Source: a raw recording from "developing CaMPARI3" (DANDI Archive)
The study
CaMPARI is a fluorescent calcium sensor that violet light converts permanently from green to red while calcium is high. Its fluorescence also dims reversibly on binding calcium, the opposite sign to GCaMP. The authors expressed CaMPARI1 and candidate variants in mice with viral vectors and compared them by two-photon imaging of visual cortex.

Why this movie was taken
It is one of many recordings made for that comparison. It shows primary visual cortex of a living P60 mouse (AAV CaMPARI 1 C10; local AAV injection), 160 µm deep by its name, excited at 950 nm, after photoconversion. Whether stimuli were shown is not stated. Left: fluorescence; active neurons should darken. Right: same area, fall below each pixel's 85th percentile in this clip, in noise units (1 black, 43 white), so dimming looks white. The clip covers 0 to 39.73 s: raw frames 1-1200 of 9640 at 30 Hz, 8 averaged per frame (about 0.27 s), smoothed in time and space. It was placed using the authors' traces, so is not a random sample. Motion and bleaching are uncorrected; these, stray light, vessel shadows and noise can also appear on the right. Scale not recorded.

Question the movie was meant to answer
Does CaMPARI1 fluorescence change over time in this field, where and when, and could any change reflect calcium rather than artefact?

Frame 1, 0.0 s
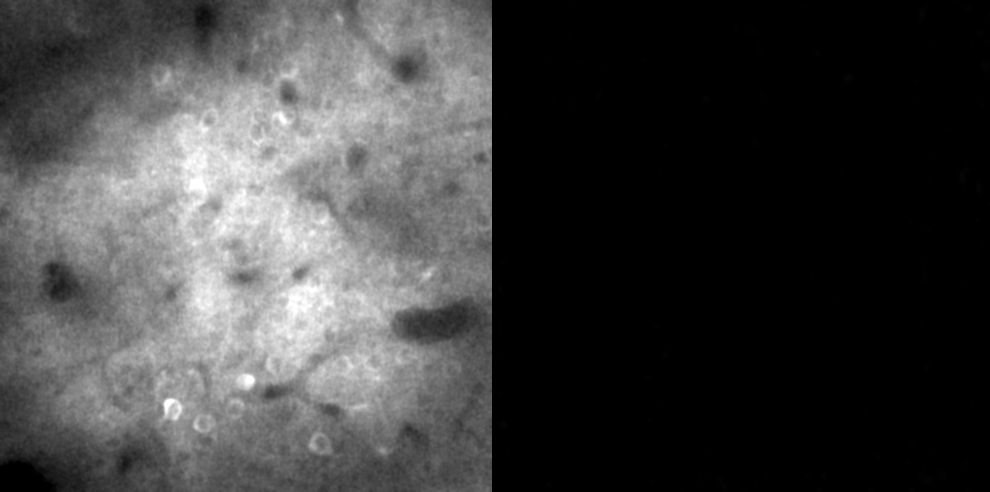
Upper-cortex neurons, probably layer 2/3 at this depth, sit in a dense mesh of dendrites and axons, the neuropil, and all of it is fed by blood vessels. CaMPARI1 fills the neuropil with a bright haze and outlines scattered cell bodies as rings, as expected for a sensor kept in the cytoplasm and out of the nucleus. One compact cell is filled throughout, perhaps because it expresses the sensor heavily, is unhealthy, or is cut through its cytoplasm. Vessels lack sensor and stay dark, as branching channels and round or elongated profiles, and larger ones above probably shade the dim margins.

When a neuron fires, calcium enters through voltage-gated channels and binds the sensor's calmodulin, which should dim the fluorescence within a fraction of a second; recovery follows as calcium is pumped out. The recording tests whether that reversible dimming can be seen in living cortex after photoconversion.

At this moment the tissue is near its brightest level for the clip, as almost no pixel in the dimming map falls below its own reference. This fits low calcium across cells and neuropil, but a fresh, unbleached sensor would look the same, so a quiet network cannot yet be concluded.

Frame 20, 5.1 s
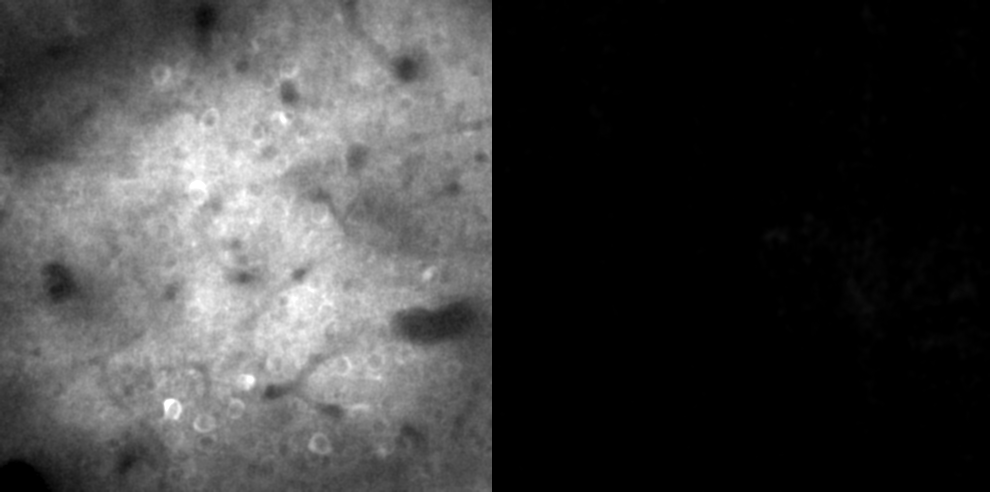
The tissue beside the large vessel is starting to lose a little signal, and the vessel itself is widening, so a blood-volume change is the first thing to consider. After about four seconds in which the dimming map stays almost empty, a faint, grainy patch appears there between 4.3 and 5.1 s and reaches toward the field's centre. The loss is only 2 to 3%, too slight to see directly. Over the same second the large vessel's dark profile widens by about 4%.

In other work, widening vessels dim fluorescence in the tissue under them even with a calcium-insensitive label, because blood absorbs light (PMC12119086). A calcium rise shared by many axons and dendrites would also spread across the mesh without picking out cell bodies, and no cell body has yet dimmed beyond its surroundings. The preceding steady stretch argues against strong bleaching, which should darken the tissue gradually and broadly. The cause of the patch is open.

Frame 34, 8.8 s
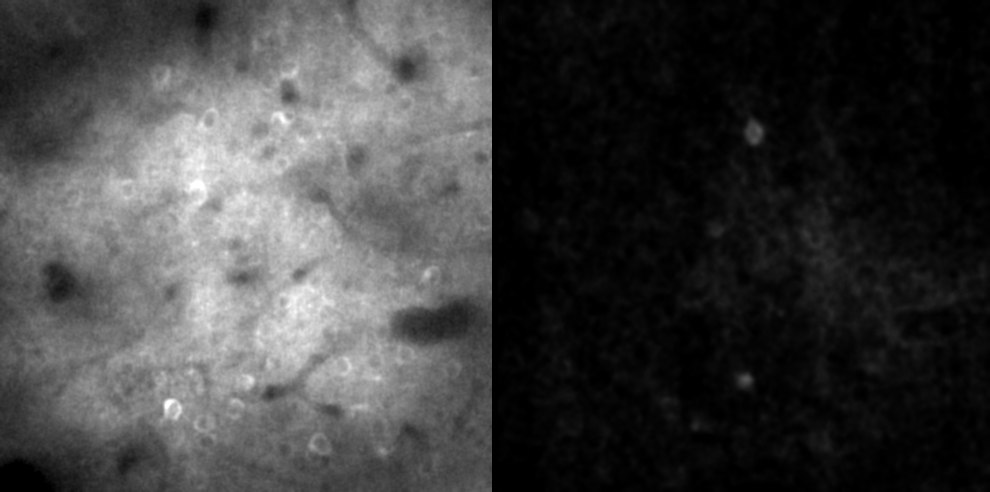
Individual neurons now lose signal beyond the tissue around them, as calcium entering firing cells would make them do. From about 7.5 s a ring-shaped neuron near the upper vessels dims, followed closely by the compact cell beside the vessel fork, and by 8.8 s each is about 10% dimmer than its own surroundings. The first loses its bright cytoplasmic rim while its dark nucleus stays in place, and the compact cell fades where it lies rather than turning into a ring. A slip in depth could do this to a single cell, but the small ring just below the compact cell loses nothing relative to its surroundings, so a shift of the whole plane is not the simplest reading.

The neuropil patch reaches a plateau near 4% loss at about 7 s, then deepens and spreads from about 8 s, as the large vessel begins to widen again. Blood absorbing more light and calcium rising in many processes would both fit this shared part.

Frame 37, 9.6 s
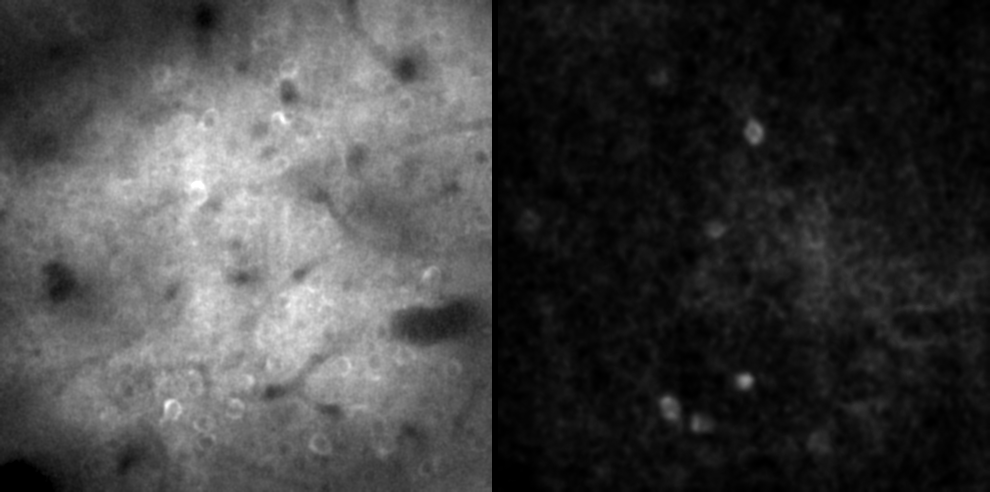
More neurons join the dimming, while others beside them do not, which favours calcium entering selected cells. The brightest ring-shaped neuron in the cluster below the vessel fork and a neighbour go from barely detectable to distinct in the dimming map, each about 8% below its surroundings by 9.6 s and still falling. The bright neuron's cytoplasmic rim visibly weakens. The compact cell continues to fade, and the ring-shaped neuron near the upper vessels reaches its lowest level. Another small ring in the cluster keeps its signal, so it stands out more clearly; a displaced plane should have changed it as well.

The neuropil loses signal over a wider area, about 9% in the field's centre, and faint rims appear beside the large vessel because it is widening. This shared loss could come from extra blood absorbing light, from calcium in many processes, or from both.

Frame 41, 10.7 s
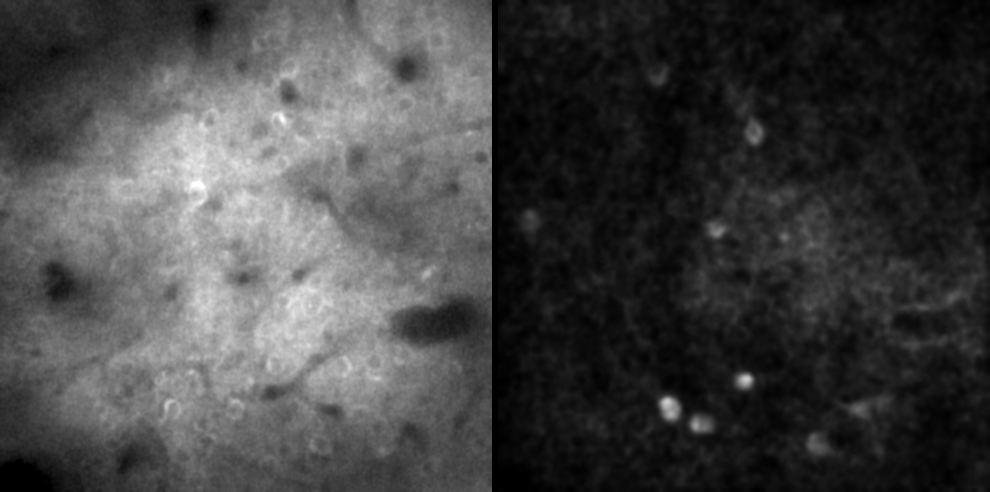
The large vessel is dilating, and at the same time a subset of neurons dims steadily. By 10.7 s the vessel's profile is about 12% wider than at the start, and dimming lines both its edges. The tissue on its two sides has moved apart by about half a pixel in opposite directions, as a widening vessel would push it; a common sideways or depth shift would not.

In the cluster below the vessel fork, the brightest neuron thins to an open arc and a neighbour loses signal too. A ring-shaped cell nearer the deep margin, a cell at the edge of the central neuropil and one far from the vessel also fade. Their outlines weaken in place. A tapering, branched patch beyond the fork, perhaps a neuron with a process, begins to dim. Rings lying between these cells keep their contrast, so calcium in particular neurons explains the pattern better than a moving plane.

The upper ring-shaped neuron begins to recover while the others are still dimming. The neuropil stays dimmed.

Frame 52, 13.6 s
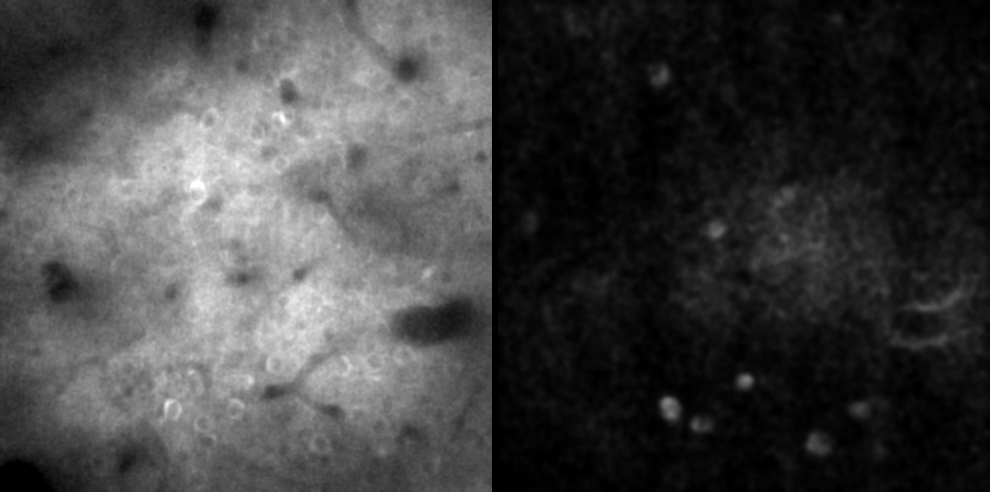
Neurons recover at their own times, so part of the dimming belongs to single cells and is reversible. The upper ring-shaped neuron comes first: its dimming falls sharply by 11.7 s and is nearly gone by 13.1 s, with its cytoplasmic rim restored around the same nucleus. It does this while the neuropil is near its dimmest and the large vessel near its widest, so neither light loss nor vessel displacement accounts for it. Calcium being pumped out and released from the sensor does.

The cells around the vessel fork reach their lowest level near 12 s, then recover partly together. The brightest closes its open arc back into a ring, and the compact cell brightens. The neuron near the deep margin does not recover yet. The tapered patch shrinks to a rounder, probably cell-body spot.

The vessel stays dilated, with dimming along both edges. The neuropil, about 12% below its bright level at 12 s, regains only a little.

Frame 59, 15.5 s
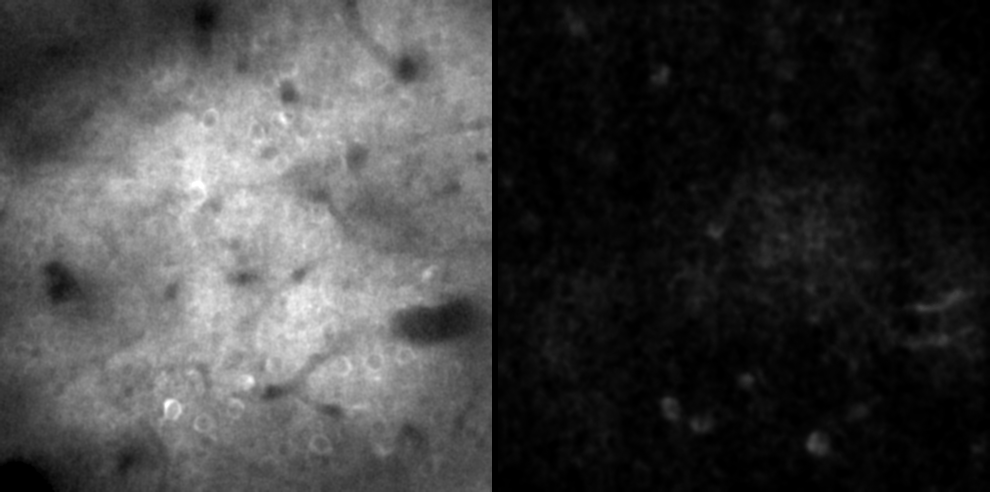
The dimmed neurons recover ahead of the large vessel, and the neuropil follows, so most of the change was reversible rather than bleaching. The compact cell by the vessel fork is again a bright, filled body, and the brightest neuron in the cluster keeps a strong rim; relative to their surroundings both have regained more than half of what they still lacked two seconds earlier. The vessel holds its widest diameter until about 14.7 s and narrows only slightly by 15.5 s. The neuropil patch fades smoothly from about 14.1 s.

Calcium clearance from cells and processes could explain this order, with vessel tone relaxing later. In other work blood volume follows calcium in cortical neurons by roughly 0.6 to 0.8 s (PMC7556878), so activity and dilation may be linked here, although a shared blood-borne light loss would also fade as the vessel narrows.

The ring-shaped neuron near the deep margin has hardly recovered and is now the most dimmed cell, with its ring still visible. Its separate course makes a cell-specific calcium signal more likely.

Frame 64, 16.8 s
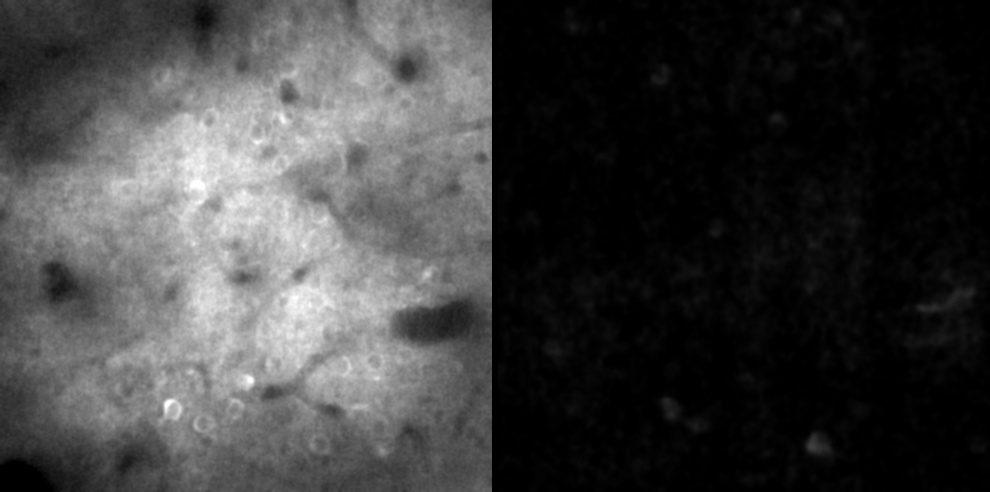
The neuropil and most neurons have nearly completed their return to baseline, so the dimming of the past ten seconds was largely reversible. The neuropil patch fades smoothly and is barely above the noise, with about 4% of the signal still missing. The compact cell stays bright and filled, while the two dimmed cells in its cluster keep only traces. The large vessel narrows over the same second, so less blood in the light path could restore the shared signal, as could calcium clearing from many processes.

The vessel relaxes unevenly: one wall is almost back, while the other stays slightly displaced and keeps a thin line of dimming.

The neuron near the deep margin remains the most dimmed, about 10% below its surroundings, and is recovering only slowly. Its dimming fills the ring, including the nuclear region. That does not count against calcium, because light collected there includes some from cytoplasm just above and below the nucleus. Slow calcium clearance, or slow release by the sensor, is a reasonable explanation.

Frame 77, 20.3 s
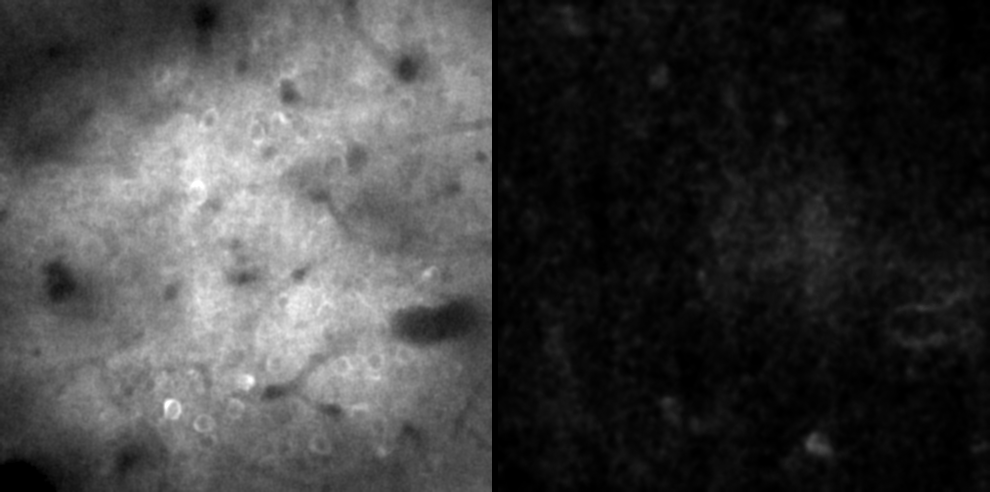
The tissue reaches a baseline and then starts a second shared dimming, so whatever drives this cycle can repeat. By 18.4 s the whole field is within about 2% of its starting brightness, which argues further against bleaching, and the large vessel is at its narrowest by 18.9 s. From 19.2 s the neuropil dims again in the same central region. The vessel widens again too, trailing the tissue by roughly half a second.

That short lag resembles the 0.6 to 0.8 s by which blood volume follows neuronal calcium in other work (PMC7556878), so a calcium rise in the neuropil is possible. Vessels outside this plane may have widened first and shaded the tissue, so the order does not settle it. The neuron near the deep margin recovers about half its remaining deficit, then dims again with the field but more than its surroundings.

One small cell near the upper vessels behaves differently. It dims gradually while everything else recovers, is about 9% below its surroundings near 17.9 s, then brightens again. This opposite timing fits calcium in that cell better than light loss shared by the field.

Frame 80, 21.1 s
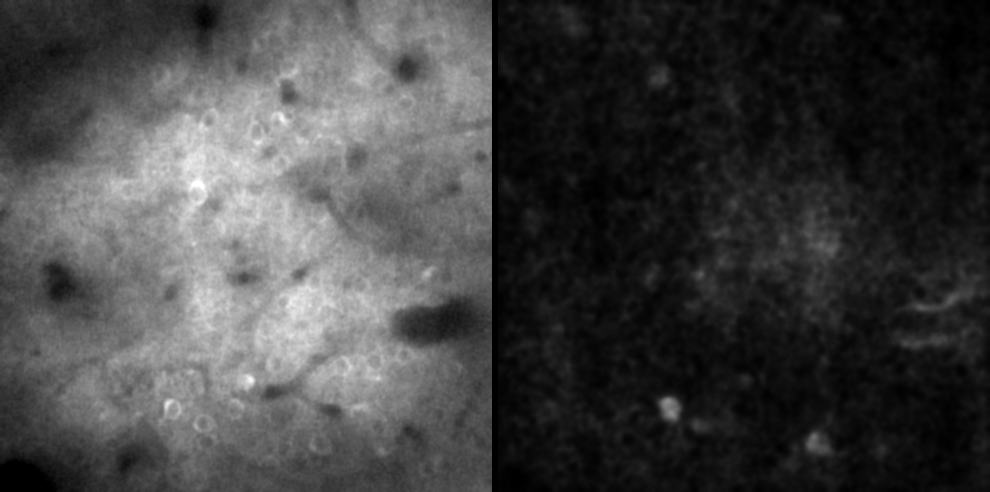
The second dimming is deepening, and the brightest neuron in the cluster below the vessel fork now joins it. From 20.3 s it falls smoothly, reaching about 13% below its own surroundings by 21.1 s, and its cytoplasmic rim weakens in place while a neighbouring ring-shaped cell changes little. The neuron near the deep margin stays dimmed without further change, so the two cells follow different time courses.

A burst of firing could raise calcium in the bright neuron this quickly, and its start about a second after the neuropil's separates it from the shared loss. The large vessel continues to widen and the neuropil patch strengthens with it, which blood absorbing light or calcium in many processes could cause.

The set of dimmed cells is not an exact replay. The compact cell, prominent early in the first cycle, shows only a hint of dimming, and the upper ring-shaped neuron shows none beyond its surroundings. Separate calcium events in different neurons fit this more easily than the same movement repeated.

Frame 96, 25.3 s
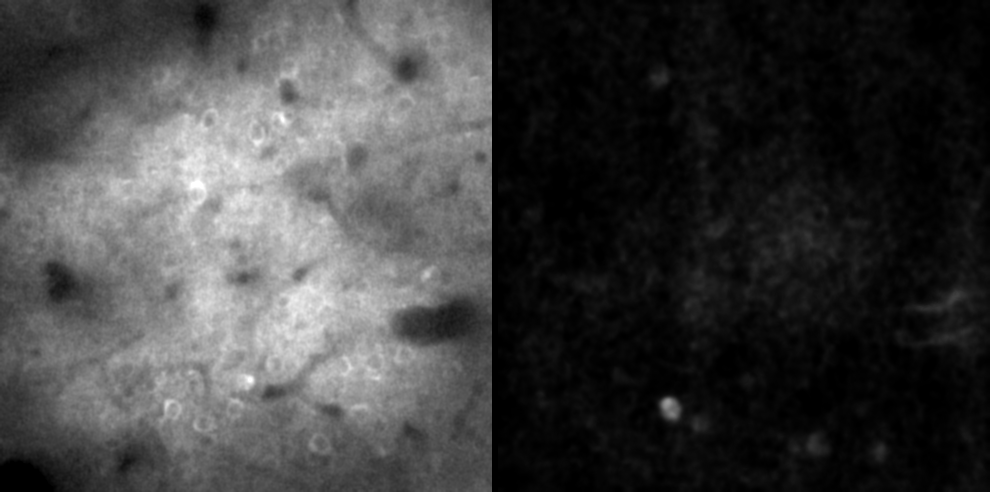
The second dimming peaks and then reverses across the field, again too reversibly for bleaching. The brightest neuron in the cluster below the vessel fork loses much more signal by 21.9 s, then holds a strong plateau until about 24 s, some 23% below its surroundings, with its rim hard to make out. The neuropil holds near its lowest level, about 12% down, from 22 to 23.7 s. The compact cell and a small cell near the deep margin peak later, at about 23 to 24 s, so the cells are not simply scaled copies of the shared loss.

Sustained firing could hold calcium high in the bright neuron. Small rings nearby keep their shape and contrast meanwhile, so a moved plane is a poor explanation for its fading.

Between 24.5 and 25.3 s the neurons, neuropil and the tissue between them all brighten as the large vessel starts to narrow. Returning light as blood volume falls would explain this shared part, with calcium clearing on top of it in the dimmed cells. The bright neuron's rim reappears, but it remains the most dimmed cell.

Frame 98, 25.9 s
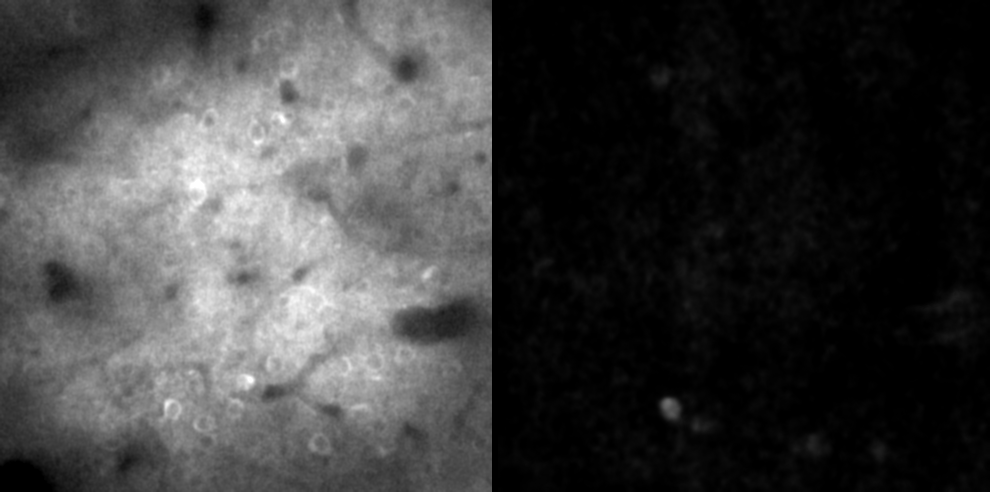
The neuropil and large vessel are well into their second return to baseline, while one neuron stays clearly dimmer. The neuropil patch is barely above noise by 25.9 s, though about 4% of its signal is still missing. The vessel narrows and both its edges fade with the patch, so falling blood volume is a good explanation for the shared brightening; calcium clearing from many processes could add to it.

The brightest neuron in the cluster below the vessel fork is recovering too, from about 15% to 11% below its surroundings in this half second, and its cytoplasmic rim is visible again. It remains the most dimmed cell. Calcium still being cleared after sustained firing, or released slowly by the sensor, could leave such a residue. Its weaker neighbour, two cells near the deep margin and one at the shaded upper margin keep faint traces, so several cells lag the tissue to different degrees.

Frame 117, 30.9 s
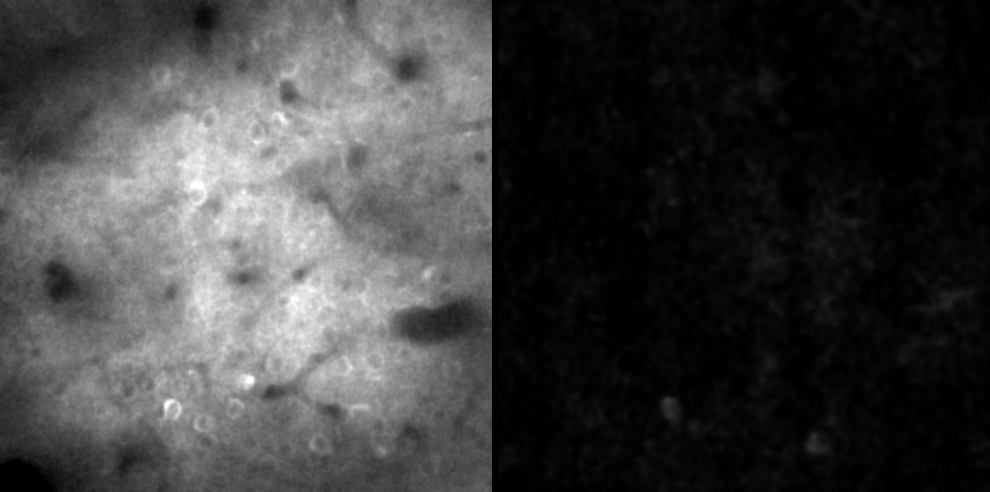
The neuropil and large vessel return to baseline by 26.9 s, but the brightest neuron in the cluster below the vessel fork does not. It is still about 9% dimmer than its surroundings when the tissue has fully recovered and the vessel is back to its narrowest, so its deficit is its own. It then stalls, dims slightly again around 28.5 to 29.1 s, and recovers to a trace by 30.9 s with a bright, closed rim. Slow calcium clearance interrupted by a little further firing would fit; so would slow release from the sensor.

The ring-shaped neuron near the deep margin does the opposite, dimming weakly until about 30 s as the bright neuron recovers. These cells are therefore not following one field-wide change.

From about 27.5 s the neuropil dims again, faintly, to roughly 5% by 29.6 s, and then holds. The large vessel widens slightly over the same time and a trace of its edge returns by 30.9 s. As in the first seconds of the first cycle, a weak shared loss accompanies a small dilation.

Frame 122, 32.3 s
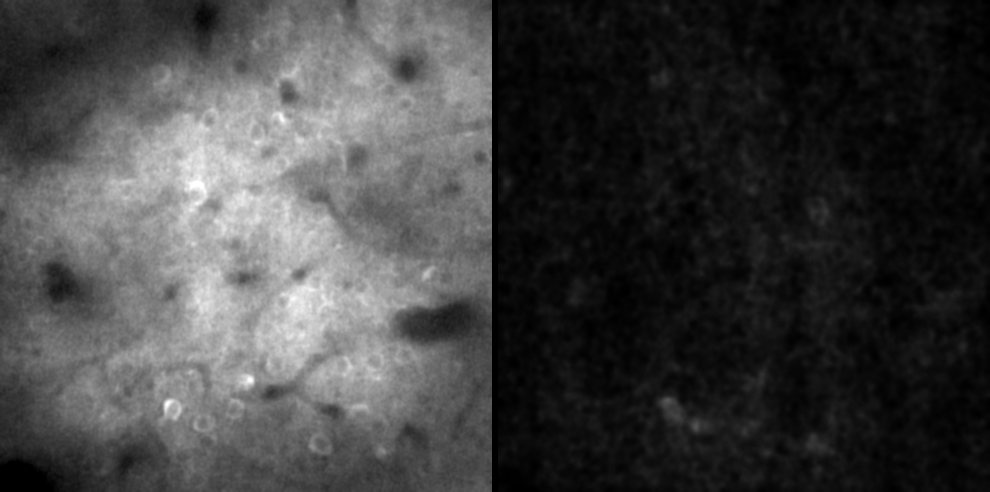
The tissue holds its weak dimming and then begins to lose signal again, so a third shared cycle is developing. The large vessel narrows slightly at first and the trace along its edge fades. The neuropil stays about 5% down until roughly 31.5 s, then falls to 7% by 32.3 s in a faint, grainy pattern spread over the field. Because the vessel is not widening as this starts, calcium in many processes is possible, although blood vessels outside the plane could still shade the tissue.

The brightest neuron in the cluster below the vessel fork stays at a faint trace until about 31.7 s, then begins to dim with its neighbour, both rims still closed. The neuron near the deep margin softens slightly.

A thin streak appears beside the compact cell from about 31.5 s, and a faint ring emerges next to the small central vessel by 32.0 s. They look like a process and a cell body losing signal together with the tissue, and calcium entry in them is a plausible but untested cause.

